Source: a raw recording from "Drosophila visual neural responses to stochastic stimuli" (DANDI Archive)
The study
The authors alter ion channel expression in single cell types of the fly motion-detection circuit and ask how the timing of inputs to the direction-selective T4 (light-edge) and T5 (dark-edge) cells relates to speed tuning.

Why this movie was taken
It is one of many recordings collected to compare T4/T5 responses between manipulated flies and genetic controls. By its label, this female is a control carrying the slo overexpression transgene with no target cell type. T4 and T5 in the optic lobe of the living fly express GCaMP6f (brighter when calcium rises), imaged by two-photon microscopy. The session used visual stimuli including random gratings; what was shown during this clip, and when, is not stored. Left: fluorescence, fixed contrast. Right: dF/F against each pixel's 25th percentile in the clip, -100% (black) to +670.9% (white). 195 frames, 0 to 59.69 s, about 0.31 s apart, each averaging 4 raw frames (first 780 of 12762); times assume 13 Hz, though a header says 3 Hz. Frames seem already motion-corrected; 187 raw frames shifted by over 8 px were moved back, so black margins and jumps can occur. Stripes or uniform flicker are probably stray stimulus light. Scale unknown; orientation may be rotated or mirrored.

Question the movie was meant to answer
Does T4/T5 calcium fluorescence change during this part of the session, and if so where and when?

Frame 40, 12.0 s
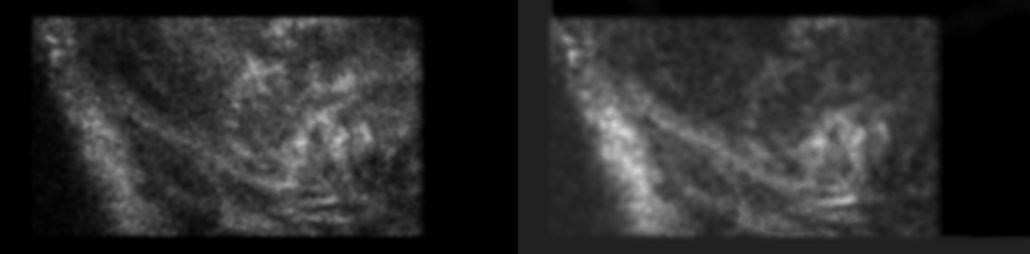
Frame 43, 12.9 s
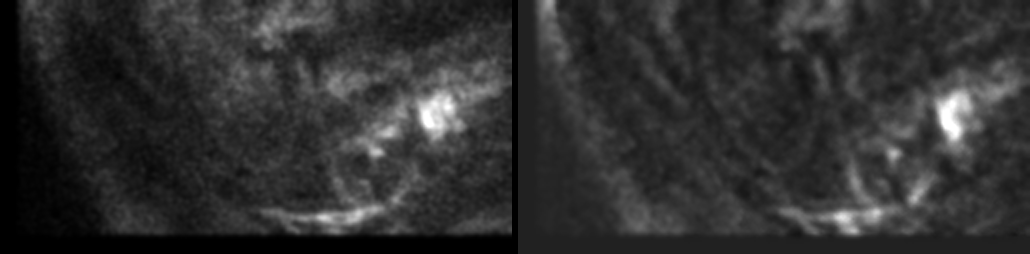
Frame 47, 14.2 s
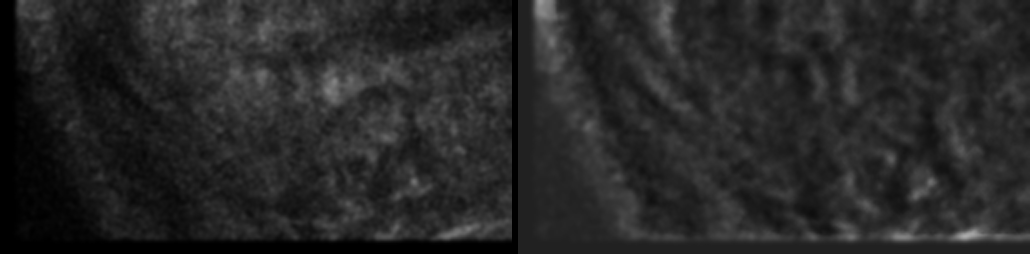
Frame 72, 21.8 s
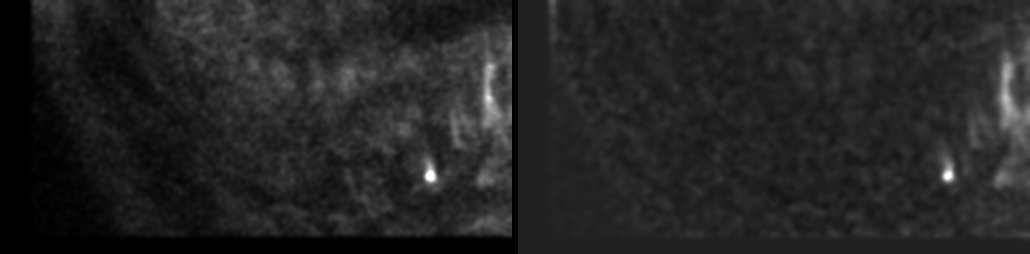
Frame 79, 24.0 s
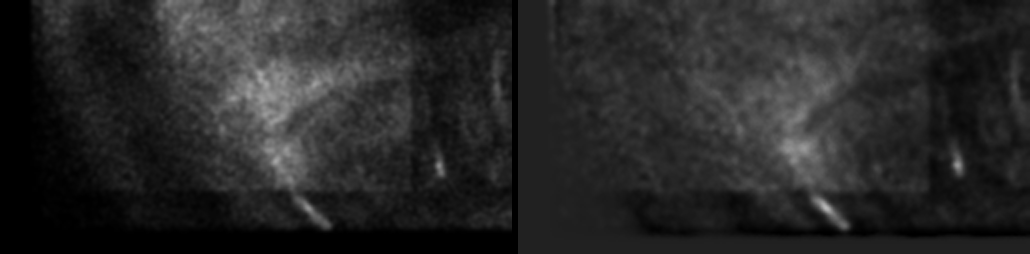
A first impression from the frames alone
One tilted process fires before the outward wave and after the inward wave. Seen: a tilted bright process occupies nearly the same tissue position at 10.2, 35.4-38.5 and 57.8 s. It leads the outward wave of bout 1 and the main stage of bout 5, but trails the inward wave of bout 3. Inference: its receptive field may lie on the far side of the visual map from the field edge, so a stimulus passes it first one way and last the other. In that case it responds to both directions, which is unexpected for a T4/T5 terminal. A dendrite or soma neurite with weaker selectivity, two superimposed cells of opposite tuning, or a stimulus turning round would also explain it. The notes treated these events separately.

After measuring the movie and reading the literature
Slanted nerve branch fires around two opposite waves
In one fly, a single slanted nerve branch of the motion-vision system lit up in three of five bursts of activity, before one wave across the tissue and after a wave running the other way, but the tissue was already active in the second wave's direction when the branch lit early, so a response to both directions is not shown.

The deciding tests cannot be run: the stimulus log is absent and the clip covers 780 of 12762 raw frames. Whether this nerve process answers opposite directions is therefore untested. What follows concerns one process in one fly.

T4 and T5 cells report the direction of moving light and dark edges, and their terminals usually respond little to the reverse direction. The first reader saw a tilted process fire before an outward wave and after an inward one.

The process is real and lights in 3 of 5 bouts: 8.9-9.5, 35.4-38.5 and 56.9-59.1 s, peak dF/F 2.26, 3.87 and 3.18. A template from bout 3 alone finds it in all three and in none of 73 quiet frames. Its shape agrees at 0.95 between bouts 3 and 5; bout 1, after local realignment, agrees at 0.83 and 0.91. The same process is thus strongly supported for bouts 3 and 5, probable for bout 1. The main waves of bouts 1 and 3 run in opposite order, rho -0.83.

The wave claim narrows to one outward and one inward wave, because bout 5's outward stage is not in the clip. Moreover, when the process fires early in bouts 1 and 5, the left strip is already active in inward order, with timing that correlates with bout 3's inward wave at +0.44 and +0.66. This inward early phase is not seen in every other fly. During 3 of 9 frames of bout 1's outward sweep the process is off the recorded field.

The reader's far-side receptive field predicts response times summing to about 46.0 s. The process gives 46.5-46.7 s: close, yet only about 3% of 560 sweep blocks sum that high. Only 16 of 185 blocks active early in bout 1 fire late in bout 3; 119 fire in its inward sweep instead. The bottom spot fires early but not late, and the lower strip is lit twice in bout 1. These count against a single edge crossing once.

A similar tilted patch occurs in 1 of 5 other flies, but it also follows the main sweeps. Averaging four frames blurs order below 0.3 s; it cannot make these events.

I favour, at about 0.55, a stimulus-locked, probably ON-responsive neurite with undetermined direction preference. T4 identity and the light-edge reading of bouts 1, 3 and 5 are inferred. A compound stimulus or two overlapping cells remain possible. The nearest opened paper, PMC5582866, gives selectivity near 0.8; only this process's timing is new. The source paper could not be read, and the record does not mention it.

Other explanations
1. Early bout 1/5 activity is a separate inward or onset event and the process may prefer a single direction, under a compound stimulus (0.28). For: inward order, and 119 of 185 early blocks also fire in the inward sweep of bout 3. Against: the process peaks 0.3 s before the lower strip in bout 1 but 3.7 s after it in bout 3, so a fixed lag to inward motion fails.
2. Two overlapping processes of opposite preference (0.17). For: no single-cell label; bout 1 correlation with bout 3 only 0.83 after realignment. Against: bouts 3 and 5 agree at 0.95. It would need bouts 3 and 5 to share one cell, or both to overlap closely.
3. Poorly selective dendrite or neurite (compatible with the best explanation). Compartment not identified; untested.
4. Motion, focus, projection or averaging artefact (<0.03). Single plane, no projection. Averaging four raw frames can blur order within 0.3 s and mix jumped positions, but not create events lasting 0.9-3 s with one shape. The shift-back margins do hide the process in part of the bout 1 sweep.
5. Spontaneous activity (<0.05). Against: bout-locked repeat, similar pattern in a second fly.
The explanations overlap, so the probabilities need not sum to 1.

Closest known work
Nearest: PMC5582866 (Haag 2017, passages opened). T4/T5 direction selectivity (PD-ND)/(PD+ND) about 0.8, for gratings and ON/OFF edges. Same: T4/T5 calcium and opposite motions. Differs: the stimulus is known there. If the two events here were opposite directions at one terminal, clipped peaks 3.87 and 2.26 give about 0.26; direction is not known, so this is conditional.
PMC8769539 (Henning 2022, passages opened): GCaMP6f in T4/T5 terminals, receptive field centres, topographic tuning, ON/OFF edges for cell selection. In the passages read, no terminal leading one sweep and trailing the reverse.
PMC13211874 (passages opened): T4/T5 sessions start with moving edges in four directions; blocking C3 raises T4 null-direction responses. Manipulated circuit.
PMC5047565 (passages opened): topographic maps of T4/T5 terminals by direction.
PMC7069908 (review; abstract only, not opened).
Left as new: only this one unlabelled process's timing in one clip, not a new principle.

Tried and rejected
Raw positions without re-registration: jumps of up to 8 native px, so all frames were realigned. The 25 s ROI rise as a fourth firing: footprint correlation 0.06 or below, single-frame template maximum 0.63 against a quiet maximum of 0.50; not accepted, not fully excluded. Fixed lag to the inward wave: -0.3 and +3.7 s at peak, rejected. Exact mirror timing: sum 46.5-46.7 s, beyond about 97% of blocks, not supported. Amplitude as proof of weak selectivity: clipping and unknown direction, rejected. Block timing in rec_15983328: poor registration, and its rho signs disagree with the other flies (E1-S3 -0.54, E5-S3 -0.30); rec_15982247 E1-S3 is -0.01 and E5-S3 -0.50 with 34 and 27 blocks. The inward-ordered early phase is thus supported in the main fly, rec_15983024 (+0.28) and rec_15983225 (+0.48), not in every fly.

